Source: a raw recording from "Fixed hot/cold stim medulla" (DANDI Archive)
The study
The authors image live larval zebrafish by two-photon microscopy while the water flowing past them is warmed and cooled, and ask how neurons of the medulla represent hot and cold stimuli.

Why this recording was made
It is one of many optical planes recorded one after another, each during its own run of the same roughly 18 min temperature sequence; it was not chosen for what it shows. Fish 72, 5 days old, nac -/-; Elavl3-H2B:GCaMP6s; plane index 8, aimed at the medulla, though neighbouring regions may be included. Each small spot is a neuronal nucleus, brighter when its neuron is active. One grey panel, 0-1068 s, 171 frames, each a 6.3 s average, so faster changes are blurred. Pixels 0.893 µm; no scale bar or clock seen. Light smoothing, fixed contrast, no motion or bleaching correction; speckle is photon noise and focus may drift. Orientation may be rotated or mirrored. Approximate temperatures: 24.8 °C at start; cooling 27-79 s to 19.6; warming 79-106 s to 24.8, 137-164 s to 30.1 and 196-217 s to 32.9; cooling 317-406 s to 20.5; warming 497-547 s to 24.7 and 627-666 s to 31.7; cooling 736-812 s to 25.8 and 869-926 s to 19.1; warming 981-1009 s to 27.8; cooling 1023-1053 s to 25.9; warming to 29.0 at the end.

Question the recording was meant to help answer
Does nuclear calcium fluorescence in this plane change with water temperature, and if so, where and when?

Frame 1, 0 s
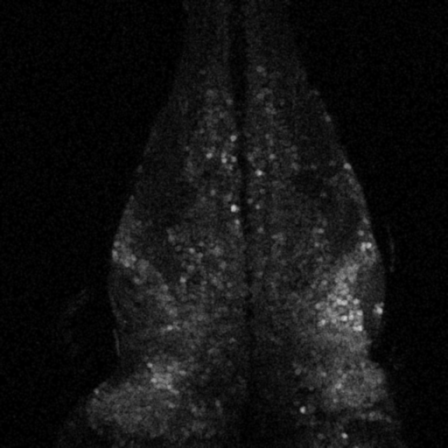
This is the hindbrain of a living five-day-old zebrafish, cut by one optical plane. The medulla probably occupies the long tapering part, narrowing toward the spinal cord, and the broader end with paired lateral lobes is probably more rostral hindbrain. A dark midline seam separates the two halves. Neuronal nuclei carry H2B-GCaMP6s, so they appear as spots, while the darker lateral zones are probably neuropil, where axons and dendrites meet and the reporter is absent.

In other larval zebrafish work, trigeminal sensory neurons detect heating and cooling in the skin and send axons into the hindbrain, where circuits transform absolute temperature and its rate of change into signals that guide swimming. The experiment will warm and cool the water to ask which neurons here follow those changes. Nuclear calcium rises and decays over seconds, so the reporter follows sustained firing better than single spikes.

At 24.8 °C, before the first cooling, most nuclei are dim. A few near the midline are bright, and one lateral cluster in the rostral half far outshines its partner across the midline. That cluster may be spontaneously active, but stronger expression or a tilted plane could also explain it. One frame cannot separate these, so this is only the baseline.

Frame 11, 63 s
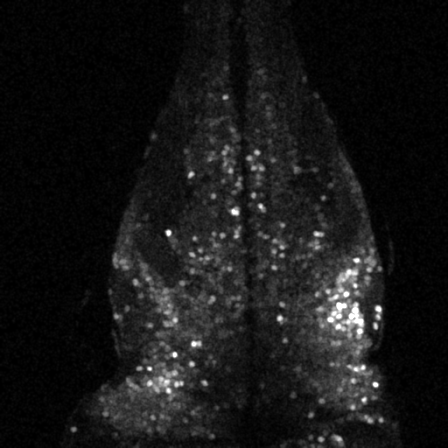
Cooling is probably recruiting a distributed set of hindbrain neurons, most strongly in the lateral rostral cluster. That cluster has a head start: several of its nuclei brighten at 13-25 s, before cooling begins at 27 s, and roughly a third of its rise by 63 s is already there. Early spontaneous firing, or arousal as the recording starts, is therefore mixed in. Many more nuclei join by 44 s, along with a rostral group across the midline. Paired groups beside the midline and scattered lateral neurons strengthen through 63 s, when the water is near 21 °C.

The staggered build-up could reflect different cold thresholds, integration of the cooling rate, or slow accumulation of nuclear calcium. Many neighbours stay dim, so a general temperature effect on GCaMP is unlikely to explain it. The plane settled slightly before 13 s and the tissue creeps rostrally by about 2 µm during cooling, but the same nuclei brighten in place, which favours activity over drift. Swimming could still contribute.

The cluster's earlier brightness may reflect expression or tilt, but its rise now looks functional; its partner across the midline responds more weakly. Rewarming will test whether these neurons follow cold.

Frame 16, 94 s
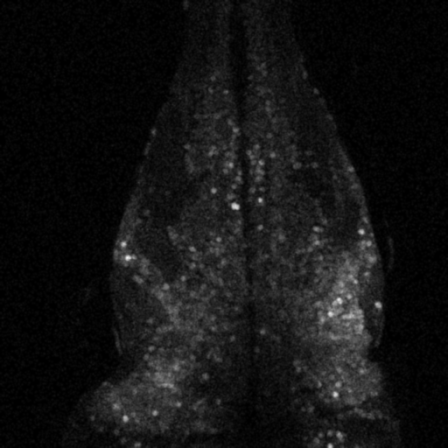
The cold-recruited population builds until about 69-75 s, with more caudal neurons beside the midline joining, then fades steeply once warming starts at 79 s. Nuclei in the lateral rostral cluster fall to about three quarters of their 75 s brightness at 82 s, half at 88 s and just over a third at 94 s; neurons nearer the midline fall faster still. One bright nucleus beside the midline persists.

At 88 s the water is near 21 °C, roughly as at 63 s, yet far fewer neurons are active. This suggests that many respond to cooling itself, or are inhibited by warming, rather than simply tracking absolute cold.

The stepwise dimming of the same nuclei fits calcium clearing after firing stops. The plane moved too: the tissue slides caudally by about 4 µm between 75 and 94 s, and different nuclei appear in the rostral lobes. Drift may exaggerate the fall, and the few newly bright lateral nuclei cannot yet be called warming-responsive. The next cooling will be a useful test.

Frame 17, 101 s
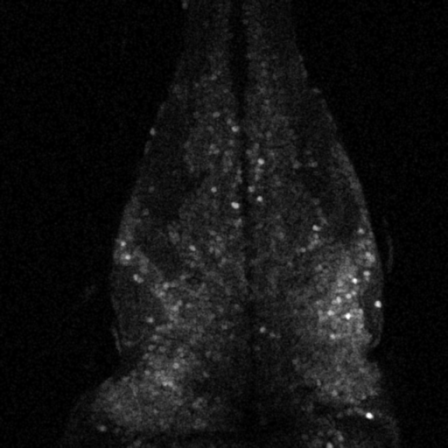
As warming continues to about 24 °C, the cold-recruited paramedian neurons fall silent while a small, different set is probably switching on. The paired groups flanking the caudal midline fade further, leaving a few isolated nuclei, including the persistent one beside the seam, now somewhat dimmer. Their decline over several frames, while neighbouring nuclei keep their positions, fits nuclear calcium decaying after firing stops.

In the lateral rostral cluster, two or three nuclei that were dim at 94 s now stand out among neighbours that were already bright, and a few nuclei in the opposite lateral hindbrain also brighten. These could be warming-activated neurons, or neurons rebounding as cold-driven inhibition lifts, but spontaneous activity or swimming could do the same.

Focus remains a caveat: several bright nuclei in the rostral lobes vanish within one frame, and another appears at the rostral edge, faster than nuclear GCaMP6s usually decays. The next warming, from 137 s, should show whether the same lateral nuclei respond again.

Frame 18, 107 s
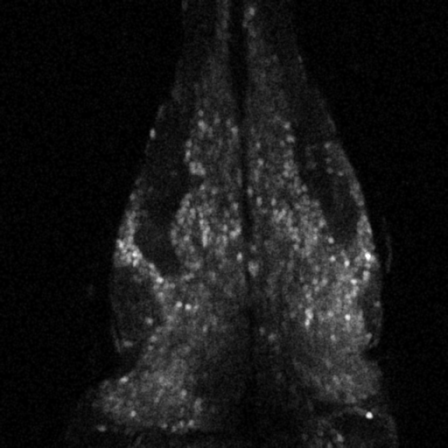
A broad, bilateral set of hindbrain neurons becomes active as warming ends near 24.8 °C, probably during a swim or struggle that also moves the brain. Within one frame the tissue flanking the midline brightens by about three quarters on one side and doubles on the other, as nuclei fill two medial bands and line the edges of the lateral neuropil. Both lateral rostral groups are also brighter, now including the side that responded weakly to cooling.

Several landmarks hold their place, including the bright rostral-edge nucleus and some now dimmer midline nuclei, so this is not a wholesale jump. Many nuclei look stretched along the body axis, which points to movement within the average, and some lateral nuclei have vanished. The neuropil stands out mainly because its neighbours are brighter.

Hindbrain motor neurons are recruited during swimming in other larval work (PMC10545542), and muscle contraction would displace the tissue. Warming may have triggered it, but one event cannot show that, and swimming was not recorded. True activity should fade in place; a return to different nuclei would favour displacement.

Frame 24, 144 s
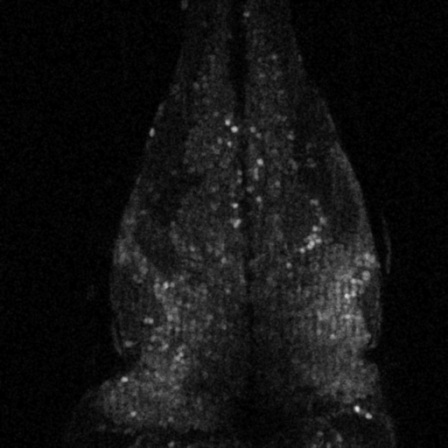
The bilateral signal at 107 s was probably real firing, with some movement added. The nuclei are sharper and just as bright at 113 s. Nuclei at those same positions then fall to about 40% at 119 s and 27% at 126 s, while the tissue outlines change little. A fall of that size in 6 s is not too fast for GCaMP6s, for which decay constants of 1.5-3 s are used in other larval work (PMC10545542, PMC10166860), although the nuclear form is slower. A brief motor burst near the end of warming fits best, but swimming was not recorded.

In the steadier plane that follows, a few neurons stay active at constant 24.8 °C. Two nuclei beside the caudal midline persist from 113 s, and a one-sided arc bordering the lateral neuropil is bright from 119 to 144 s. Both precede warming at 137 s, so it cannot have recruited them; delayed responses, spontaneous firing or tilt remain possible.

Neurons in the strong lateral rostral cluster brighten at 126-132 s, then dim around warming onset, suggesting a brief spontaneous bout or perhaps suppression by warming. By 144 s, near 26 °C, no broad warming response is evident; a small rostral group opposite has brightened, but only in this frame.

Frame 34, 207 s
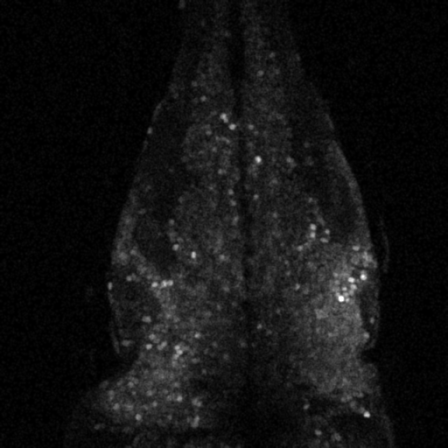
A few neurons along the caudal-lateral margin of the strong cluster may respond to rising temperature, while most of the cluster stays quiet. These margin nuclei brighten by 157-163 s as the water approaches 30 °C, are partly dimmed at 170 s, shine again at 176-188 s while the water cools slightly towards 29 °C, fade by 195 s, and brighten once more by 207 s in the next warming. The extra bout between the two rises weakens a simple warming response, so spontaneous firing, arousal or swimming could contribute. The cluster as a whole shows no increase in either rise. A small group across the midline, first seen at 144 s, also stands out around 157-163 and 207 s.

A second set behaves differently: a string of nuclei medial to the cluster and a paramedian pair on the opposite side stand out at 163 s, stay lit while the water is near 29-30 °C, then largely vanish by 207 s. They may signal sustained warmth, but their loss in hotter water argues against simple temperature tracking.

The plane also shifts around 176-195 s and partly returns by 207 s, so focus could mimic both patterns.

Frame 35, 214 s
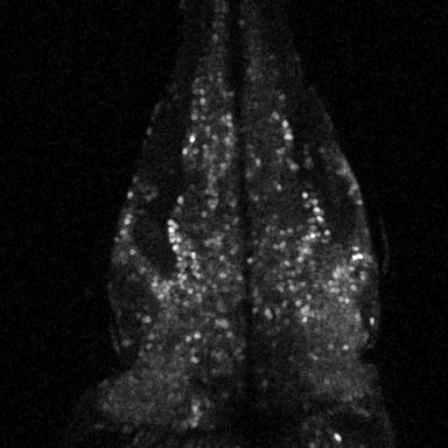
A large, bilateral population of hindbrain neurons becomes active near the end of this warming, with the water at about 32 °C. Nuclei bordering the medial edge of both lateral neuropils now form bright strings, the tissue rostral and medial to them fills with active nuclei, and caudal paramedian columns light up, more densely on one side. The tissue beside the midline brightens by about 60-80% in one frame, while the rostral lobes do not brighten.

Several nuclei in these strings were already visible at 207 s and keep their positions, and the new ones look round rather than stretched, which favours real firing. Yet the brightest nuclei of the lateral rostral cluster and many in one rostral lobe disappear in the same frame, too broadly and suddenly for adaptation alone, so the plane probably moved too.

This is the second bilateral burst late in a warming, after 107 s, although a different set of neurons leads it, with the neuropil-bordering strings brightest. A heat-triggered swim or struggle could both recruit motor circuits and displace the brain. Gradual fading in place would support activity.

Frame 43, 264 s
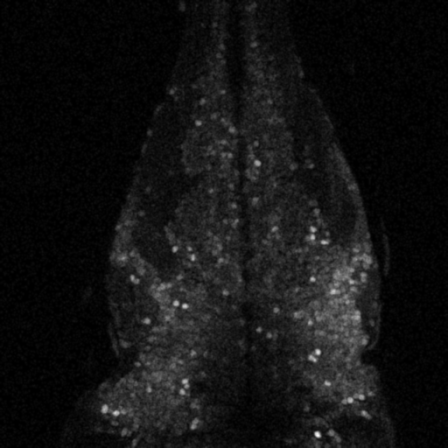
Most neurons recruited late in the warming fall quiet although the water stays near 32.9 °C, so they probably signal the temperature rise, or a behaviour it triggered, rather than sustained heat. On the side of the strong lateral rostral cluster, the string bordering the neuropil stays bright at 220 s, then thins in place until only a few nuclei remain by 258-264 s. This gradual loss fits calcium clearing as firing adapts, and supports real activity at 214 s.

Its partner string opposite is still bright at 220 s but mostly dim by 232 s, and the caudal columns fade even sooner. Faster adaptation or a tilted plane could explain that asymmetry. The strong cluster is bright again at 220 s, so its disappearance at 214 s was probably displacement; it then dims into the plateau, as before.

A few nuclei medial to that cluster stand out from 232 to 245 s before weakening, perhaps a delayed response. Small rostral groups remain bright on both sides at 264 s, but focus changes leave their link to warmth uncertain.

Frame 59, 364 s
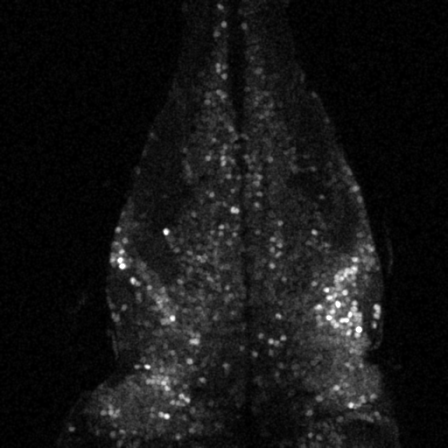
Cooling recruits the strong lateral rostral cluster again, and this time the water is still warm, so these neurons probably signal falling temperature rather than absolute cold alone. The cluster stays dim through the warm plateau to 314 s. Individual nuclei stand out by 333 s, near 30 °C, and they intensify through 346 s to a dense bright group at 364 s, near 26 °C, warmer than the first cold response needed. This repeats the first cooling and makes drift or chance swimming less likely there.

Another group moves even earlier. Nuclei in the far caudal columns flanking the midline, toward the spinal cord, brighten from about 320-333 s, are most numerous near 352 s and thin by 364 s. They barely joined the first cooling, so a response to the start of a fall from hot water is possible, but a passing focal plane could also reveal them. Caudal paramedian columns build up too, and a smaller lateral group brightens on the opposite side, so the response is bilateral but asymmetric.

Small rostral pairs on both sides persist from the plateau to 346 s, then are gone by 364 s. They could be sustained-warmth neurons falling silent, but rostral landmarks also change, so a focus shift may have removed them.

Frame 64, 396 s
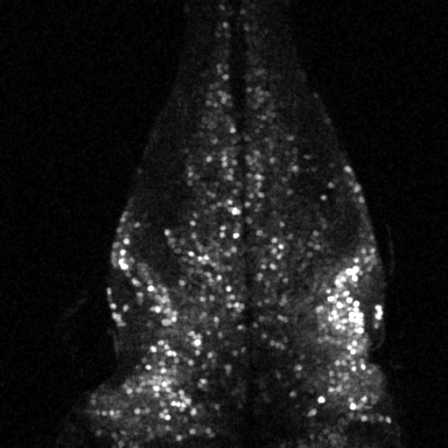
Continued cooling recruits many more hindbrain neurons, now in both halves, while the strong lateral rostral cluster keeps strengthening. The cluster's rise above its warm baseline roughly doubles between 364 and 396 s, with new bright nuclei mainly along its lateral and rostral edges. Neurons in the rostral lobes, the opposite lateral group and the paramedian columns start from about 364-377 s, near 24-26 °C, reach half their final strength at 383-395 s, near 22-23 °C, and by 396 s many stand out. The cluster reached that half-way point at 376 s, so it leads by only about 5-20 s and the two stages overlap.

The cluster may respond earlier to falling temperature, while later neurons may need colder water, integrate the fall over time, or receive input from it. Slower calcium clearance in the cold could enlarge the signal.

Most nuclei brighten in place over several frames, so drift is a poor explanation here. Not all follow: a small paramedian group on the cluster's side dims, and an isolated nucleus at the opposite neuropil border fluctuates without following the wave. This argues against a uniform temperature effect on GCaMP. Holding the water cold should separate cold level from cooling rate.

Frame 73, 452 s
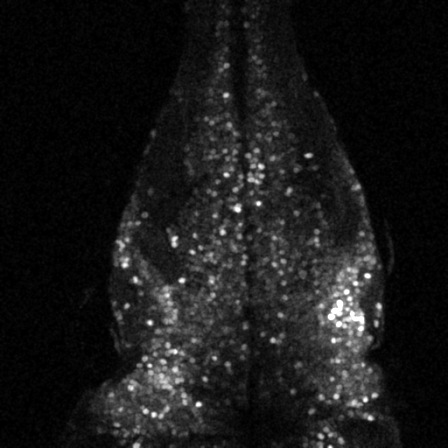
Most of the cold-recruited neurons are adapting although the water goes on cooling slowly, from 20.5 °C at 406 s to about 19.5 °C, so the broad wave probably reports the steep fall in temperature more than cold itself. Activity peaks around 402-415 s, as steep cooling ends. By 427 s the rostral paramedian neurons, opposite lateral group and rostral lobes are fading, and by 452 s they keep roughly half of their peak signal; many nuclei are still bright.

The strong lateral rostral cluster loses its edges first, but keeps about two thirds of its signal 46 s into the hold, too long to be calcium clearance alone. Some of these neurons therefore probably combine a response to cooling with a sustained cold signal. The caudal columns beside the midline hardly fade at all, most clearly on the cluster's side, which makes them the best candidates for sustained cold.

The tissue creeps by only about 1-2 µm, mostly before 427 s, and the outlines are then steady. A very bright lobe nucleus dims in place over two frames between 440 and 452 s, as calcium would after firing stops. Adaptation rather than focus drift therefore explains most of the decline.

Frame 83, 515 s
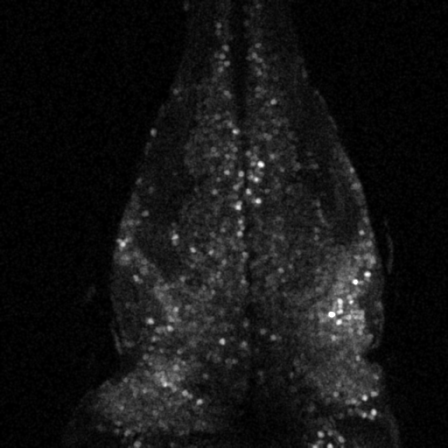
Warming probably withdraws drive from, or inhibits, neurons that stay active in the cold. Through the hold, as the water drifts from 20.5 to 18.5 °C, the strong lateral rostral cluster keeps a bright core for about 90 s, at roughly half of its peak signal, while the rostral lobes fade to about a third. The caudal columns do the opposite: on the cluster's side they regain their peak level, and far caudal nuclei toward the spinal cord multiply until 490-503 s. This strengthens the case for a sustained or slowly integrated cold signal alongside the adapting response to cooling.

The core is still bright at 503 s, just after warming starts. By 515 s it shrinks to a few bright nuclei and most of the hindbrain dims, although the water is only near 21 °C, a temperature at which many neurons were active during cooling. Direction of change therefore probably matters as well as temperature.

Surviving nuclei and the neuropil borders largely keep their places. Warmer tissue may clear calcium faster or dim GCaMP, adding to the widespread loss, but several caudal midline nuclei persist, making a purely uniform effect unlikely.

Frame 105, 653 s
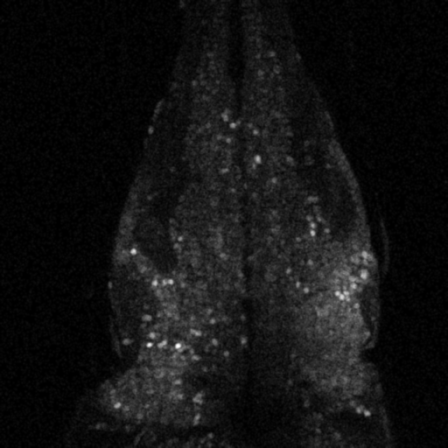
Warming brings a brief bilateral burst of hindbrain activity at 528 s, near 22 °C. The paramedian tissue brightens by about 40-60% in one frame and the string bordering the neuropil on the cluster's side doubles. Nuclei keep about 90% of their brightness at 534 s and 45% at 540 s in the same places, so this is probably real firing. Many are the neurons lit at 107 s, again in a warming, and slight stretching suggests that the brain moved, perhaps in a swim.

The cold-responsive core falls quiet by 540 s, and some of its nuclei return at 584-609 s, when the water is steady near 25 °C. This may be recovery from suppression by warming, or spontaneous firing.

By 653 s, in the next warming and near 29.5 °C, that core is dim again, while nuclei just caudal to it stand out. Nuclei medial to it, the string bordering the neuropil, and neurons along the opposite neuropil and rostral half also brighten a little. The lateral region thus probably mixes cooling- and warming-responsive neurons. Neuropil outlines change as the water warms, so a shifting plane could contribute to this slower change.

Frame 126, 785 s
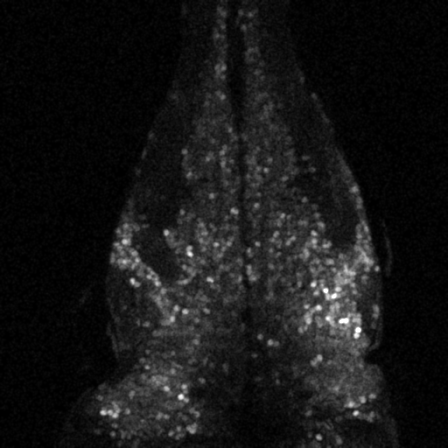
Cooling again recruits the lateral rostral cluster while the water is still warm, which strengthens the case that these neurons signal falling temperature. Before that, another bilateral burst comes late in warming, at 660 s near 31 °C. It lights the neuropil-bordering strings and caudal columns, largely the neurons lit at 214 s, and then fades in place. The string on the cluster's side is fullest at 666 s, as warming ends, then thins through the 31.7 °C plateau to a few nuclei by 716-741 s.

Only a few nuclei in the core stand out at 766 s, 30 s into cooling and near 29 °C. By 785 s, near 28 °C, the cluster is dense and bright. In the same single frame the opposite lateral group, paramedian neurons and neuropil borders brighten together, by about 40-70% beside the midline and along the strings. The broad cold wave at 377-396 s built up over several frames, so this sudden onset looks more like a burst, perhaps with swimming, than a cold response at an unusually warm temperature.

Small rostral groups beside the midline hold their positions from 741 to 785 s, favouring real activity there. The caudal pattern and neuropil outlines change little at 785 s.

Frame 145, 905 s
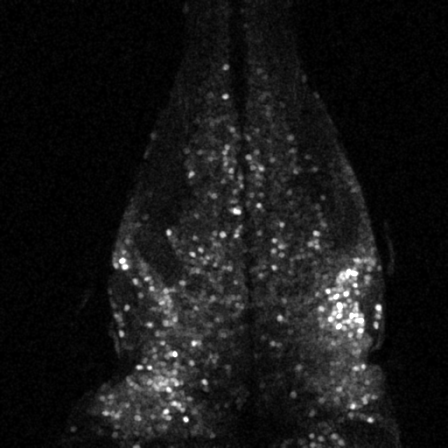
Cooling recruits hindbrain neurons in an overlapping order again: first the strong lateral rostral cluster, then a broader bilateral population. The cluster stays bright at 804 s, late in the previous cooling, then adapts in place to a few modestly bright nuclei by 842 s, as the water drifts from 25.8 towards 24.5 °C. Several core nuclei brighten again by 867 s, around or just before steep cooling resumes at 869 s, so the slow drift or spontaneous firing may have given them a head start. The cluster is dense by 886 s, near 23 °C. The paramedian columns, opposite lateral neurons and rostral lobes climb from 880-890 s and are strongly active by 905 s, near 21 °C.

A small midline trio level with the cluster keeps its place, arguing against major drift. In contrast, the broad activity at 785 s was back to baseline by 792-798 s although cooling continued, and the outlines hardly changed, so it was probably a brief burst rather than a cold response. This wave's timing fits a need for colder water or integration of the fall over time: here, as at 383-395 s, most of the broad population reaches half strength only near 21-23 °C.

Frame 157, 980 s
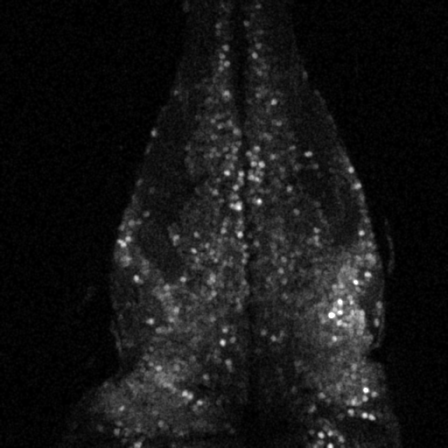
Cold-recruited neurons adapt again once the temperature stops falling, while caudal columns beside the midline strengthen. The broad bilateral population is strongest around 917-930 s, as cooling ends near 19.1 °C. During the hold the lateral rostral cluster thins in place from its caudal end but keeps a compact bright core up to 974 s, at about 60% of its peak signal. This repeats the earlier pattern of a large adapting response with a smaller sustained one; the hold itself lasts only about 45 s.

Nuclei in the far caudal columns, toward the spinal cord, become more numerous on both sides from about 942 s and are most active around 967-974 s. The same late build-up occurred in the previous cold hold, so these neurons probably integrate cold slowly or receive delayed descending drive.

Between 974 and 980 s the core falls to about a quarter of its peak and the rostral lobes dim, many nuclei fading in place. Warming has just begun, at 971 s, but the water has risen by less than 1 °C. Its first rise may therefore be enough to withdraw cold drive, although midline nuclei also shift slightly caudally, so focus drift may exaggerate the loss.

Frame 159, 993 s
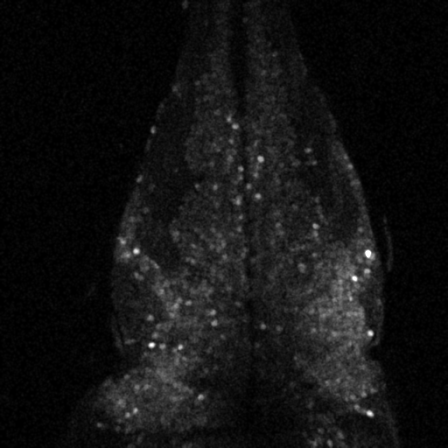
Warming is probably switching off the cold-driven hindbrain activity, as at 79 s and 497 s. Between 980 s and 993 s, as the water climbs from 19.5 °C to roughly 23 °C, the last bright core nuclei of the lateral rostral cluster fade, and the paramedian and caudal columns are reduced to a few isolated nuclei. Many are still in place but dimmer at 986 s, which fits calcium clearing as firing stops.

A few neurons go the other way. At the lateral margin just caudal to the cluster, one nucleus brightens through 986 s to become the brightest there, near where nuclei stood out during warming at 653 s. One at the opposite margin climbs steeply between 986 and 993 s. These may be warming-activated or released from inhibition, so uniform thermal dimming of GCaMP cannot explain everything.

By 993 s the tissue has shifted slightly caudally and the midline trio level with the cluster is replaced by other nuclei, so other new spots in the opposite lateral hindbrain may be focus changes.

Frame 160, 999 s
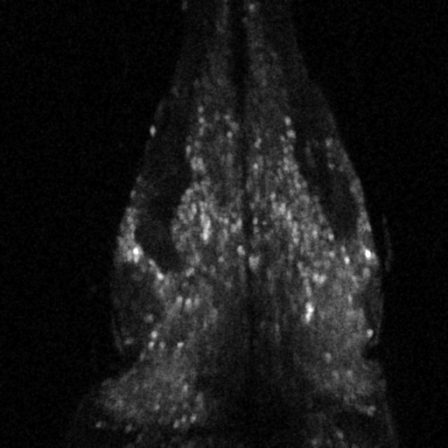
Rapid warming has probably triggered a swim or struggle, which both recruits hindbrain circuits and moves the brain. Within one frame, near 25 °C, nuclei fill bilateral bands beside the midline and line the medial edges of both neuropils. The paramedian tissue doubles in brightness or more and the string on the cluster's side rises about 2.5-fold, while the rostral lobes stay flat. No resting plane seen so far has been this bright there, so displacement alone is a poor explanation. Several medial nuclei are stretched along the body axis, and isolated midline nuclei bright at 993 s vanish, so the brain also moved within the average.

Nuclei at both lateral margins, including the one just caudal to the strong cluster, stay bright in place, and a few neighbours brighten on the opposite side. These are candidates for warming activity separate from the burst.

Similar bursts came during warming at 107, 214, 528 and 660 s, at temperatures from about 22 to 32 °C, so the rise may matter more than the level. The pattern here most resembles 107 and 528 s, the cooler bursts. Swimming was not recorded. Gradual fading in place would support real firing.

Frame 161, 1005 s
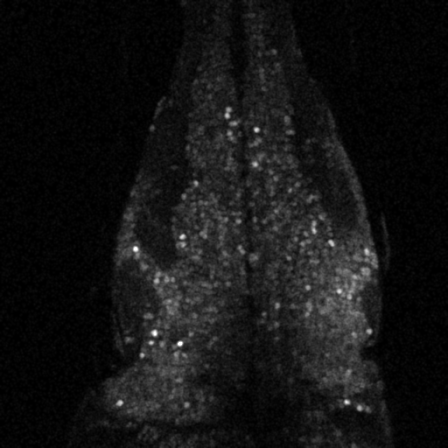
The burst of 999 s is fading while the brain settles, which supports real firing as well as movement. In one frame, with the water still warming at roughly 26-27 °C, the paramedian tissue loses about two thirds to three quarters of its gain and the strings bordering the neuropils also dim, but nuclei at the same positions still keep more than half of their brightness. That is gradual enough for GCaMP6s to follow firing that has stopped; complete disappearance would have favoured displacement. Nuclei are round again instead of stretched, and isolated nuclei beside the caudal midline stand out once more. Their return suggests that they had left the plane or been blurred rather than fallen silent. A swim-related motor burst is likely, though swimming was not recorded.

The lateral margin nucleus opposite the strong cluster stays bright in place, so it remains a candidate warming-activated neuron. Its counterpart just caudal to the cluster dims, which weakens its case, through focus change or adaptation. Several nuclei within the cluster region and a pair bordering the opposite neuropil now stand out, but a changing plane could have revealed them.

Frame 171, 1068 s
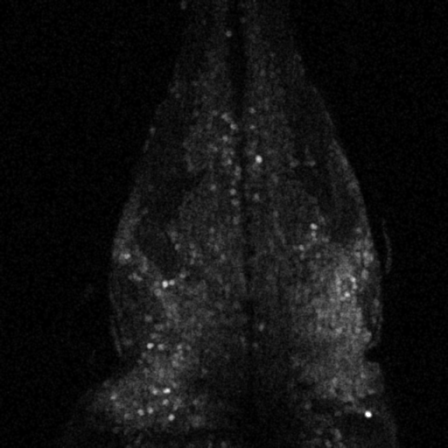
Cooling by only about 2 °C draws, at most, a weak response near the strong lateral rostral cluster. Near 27 °C at 1037 s, few nuclei stand out. At 1043-1049 s several at the cluster's caudal-lateral margin brighten while the core stays mostly dim, and they are already fading at 1055 s, when the water is coolest. No broad wave follows. Thirty seconds into the 736 s cooling, the response was similarly sparse, so the core neurons probably integrate a longer fall, or need colder water, rather than simply detect its onset. The margin nuclei also brightened in earlier warmings, so they may not signal cooling at all.

The timing is only suggestive: between 1037 and 1043 s, a stretched nucleus beside the midline and bright nuclei in the opposite rostral lobe vanish, which points to a focus shift.

The margin nucleus opposite the cluster dims by 1011-1018 s, as warming ends, although the water stays warm. It may therefore follow rising temperature rather than warmth, but one event cannot show that. A small group medial to the neuropil on the cluster's side persists through both reversals, so it does not simply follow temperature direction. Rostral nuclei seen at 1068 s may be warming-related, but the outlines have changed again and the run ends untested.

